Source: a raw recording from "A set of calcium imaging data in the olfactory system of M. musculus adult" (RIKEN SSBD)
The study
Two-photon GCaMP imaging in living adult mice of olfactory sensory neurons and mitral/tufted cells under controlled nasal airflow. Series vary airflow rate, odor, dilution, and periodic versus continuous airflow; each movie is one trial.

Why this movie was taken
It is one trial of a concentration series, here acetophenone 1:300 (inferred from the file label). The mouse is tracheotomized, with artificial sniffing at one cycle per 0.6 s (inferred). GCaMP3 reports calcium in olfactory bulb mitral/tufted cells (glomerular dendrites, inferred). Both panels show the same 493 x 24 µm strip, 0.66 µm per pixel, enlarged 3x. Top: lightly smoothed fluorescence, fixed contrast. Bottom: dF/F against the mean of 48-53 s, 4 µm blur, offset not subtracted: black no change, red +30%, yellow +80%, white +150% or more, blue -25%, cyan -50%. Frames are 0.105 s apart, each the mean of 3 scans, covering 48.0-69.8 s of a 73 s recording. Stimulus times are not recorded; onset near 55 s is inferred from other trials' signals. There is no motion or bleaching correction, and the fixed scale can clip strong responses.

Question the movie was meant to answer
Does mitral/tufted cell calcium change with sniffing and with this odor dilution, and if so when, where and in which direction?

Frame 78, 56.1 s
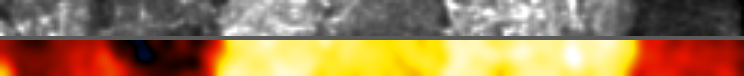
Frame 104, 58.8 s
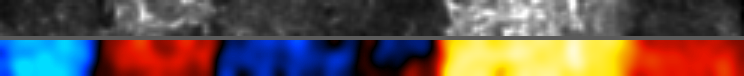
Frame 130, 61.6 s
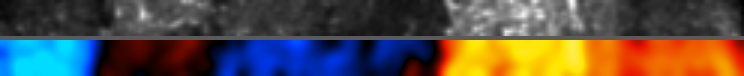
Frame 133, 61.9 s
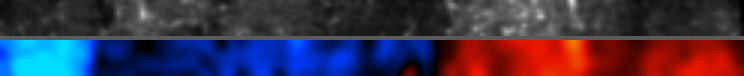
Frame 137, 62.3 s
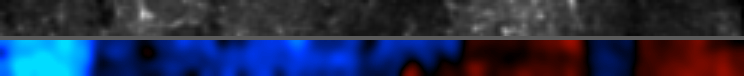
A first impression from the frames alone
A glomerulus switches sniff phase during odor and returns to its original phase afterward. Seen: before odor it peaks about half a cycle from the end glomerulus. From about 56 s it pulses with the tufts past mid-strip (57.2, 57.8, 58.4 s), and by 63.0 s its peaks again fall at the old phase on the 0.6 s pump clock. Known: odor can shift mitral/tufted sniff timing. Inference: two inputs may reach the same tufts at different times, a late airflow-driven one (or rebound from inhibition) and an odor-driven one on inhalation. The return suggests the change is a momentary competition between inputs and not lasting plasticity.

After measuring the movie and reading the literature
Odor flips one glomerulus's sniff timing, then reverts
In one trial from one mouse, one of seven patches of smell-processing fibers, which normally brightened half a sniff out of step with the others, brightened in step with an odor-responding patch while odor was on, then went back to nearly (not exactly) its old timing.

Glomeruli of the olfactory bulb pulse with each sniff even in clean air. The first reader saw one (B) pulsing half a cycle away from its neighbor, joining an odor-responding one during odor, and going back afterwards. This is one glomerulus of seven zones, in one trial; no other movie could be opened.

What is seen. B was anti-phase in 11 of 11 cycles before odor, 0 of 8 during, and 11 of 11 after; all 8 odor cycles fell at the odor phase. On the 0.6 s clock its peak went from 0.592 to 0.204 s, within 14 ms of the responding glomerulus E, then to 0.557 s. Of 24 sub-blocks 23 could be measured, and 23 of 23 switched and came back. A far-end glomerulus, G, held its timing, so the pump did not shift. Clipping, motion and the three-scan averaging do not produce it. Scattered light would need 85% of E's pulse to land in B, while little pulse lies between.

What limits it. The return is not exact: B comes back about 21 degrees early (interval -42 to -2 relative to G), and its amplitude takes about two seconds to recover. The movie ends about 8 s after the odor response, so 'no lasting plasticity' is untested.

Why it happens is untested. The leading reading is that a strong inhalation-locked odor drive outweighs a weaker late rhythm. At odor end the pulse shrinks and reappears at the old timing; a simulated smooth lag over 1.2 s does not fit, though the simulated switch is not an exact fit either and faster rotations were not tried. A test for the old rhythm persisting during odor failed to support it. Phase advance of the same cells released from inhibition, already published (PMC7378796), is not excluded. B's rhythm returns while A, C and D hardly pulse, so rhythmic inhibition from those three is an unlikely source; others remain possible.

One addition: E, in phase before odor, was anti-phase in 9 of 11 cycles after it. It drifted there over about three seconds, and A, C and D show no such late rhythm, so a hidden shared rhythm is only weakly supported.

The probable source, Iwata and colleagues 2017, could not be opened; its title, on phase coding of odor identity, suggests odor-dependent phase is its main result. Odor-changed respiratory patterns are known from recordings (PMC3432043). What remains new is one clear, reversible, near half-cycle flip in a whole glomerulus.

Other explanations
1. Odor-evoked phase advance of the same cells released from baseline inhibition (published). For: known, goes with excitation. Against: apparent change 107-144 deg in 23 of 23 blocks, larger than the roughly 60 ms in PMC7378796, though preparation and signal differ. About 22%; it overlaps with the main explanation and the pixels do not decide between them.
2. Mitral versus tufted or other processes in one glomerulus dominating in turn. For: odor phase varies across B, about -22 to -74 deg. Against: 23 of 23 blocks switch. About 12%.
3. Scattered light or neuropil over an unchanged native pulse. For: adding E's pulse arithmetically could mimic a flip. Against: needs 85% of E's pulse while the zone between carries about 0.4 units against 4.6 in B; some spill exists at B's left border (0.75-1.0 units). About 3%.
4. Pump change, motion, clipping, averaging. Against: G steady, 0% clipping in B, shifts <0.1 native px. Averaging is the same for all zones, gives 5.7 samples per cycle, and a further 2-fold averaging left the phases at -178, -49, 162 deg. The excerpt omits the start and last 3 s, so only the late fate is affected. About 3%.

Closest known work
Nearest, opened: PMC7378796. Odor-evoked phase advance in putative mitral cells (268.6 to 206.7 ms after inhalation) with putative tufted timing unchanged; cites Fukunaga 2012 and Igarashi 2012. Same: odor moves sniff timing with excitation. Left as new: a near half-cycle flip of a whole glomerulus with return within about a second, in one trial.
PMC3432043 (opened passages): odor can change the respiration-locked discharge pattern type of rat mitral/tufted cells. Differs: membrane recording; no return in the passages read.
PMC6597857 (opened passages): clean-air inhalation alone can suppress mitral/tufted calcium, so a late-phase rhythm may come from inhibition. Differs: no switching in the passages.
PMC13116878 (opened passages): summarises airflow-responsive glomeruli in Iwata 2017. Not about odor phase.
PMC5179112 (abstract only): excitation at inhalation/exhalation transition, then inhibition.
PMC6596515 (Wu 2017): not openable.

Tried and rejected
Scatter from E; clock drift (frame interval known only to about 0.5%, so B was referred to G and F); motion and clipping; further averaging. Came out against or undecided: sub-block regression for a persisting native component; second-harmonic search for a leftover native pulse in B (h2/h1 0.145, no more than E's 0.169); exact return of phase (about 21 deg early); an abrupt switch in E (gradual). My first report called B's residual comparable to fit errors; the bootstrap shows it is small but probably real. The first run of the regression failed with a code error. Searches 7, 8, 10-14, 21, 26, 29 returned no titles or openings describing a glomerulus that switches phase and returns; most hits were not opened.

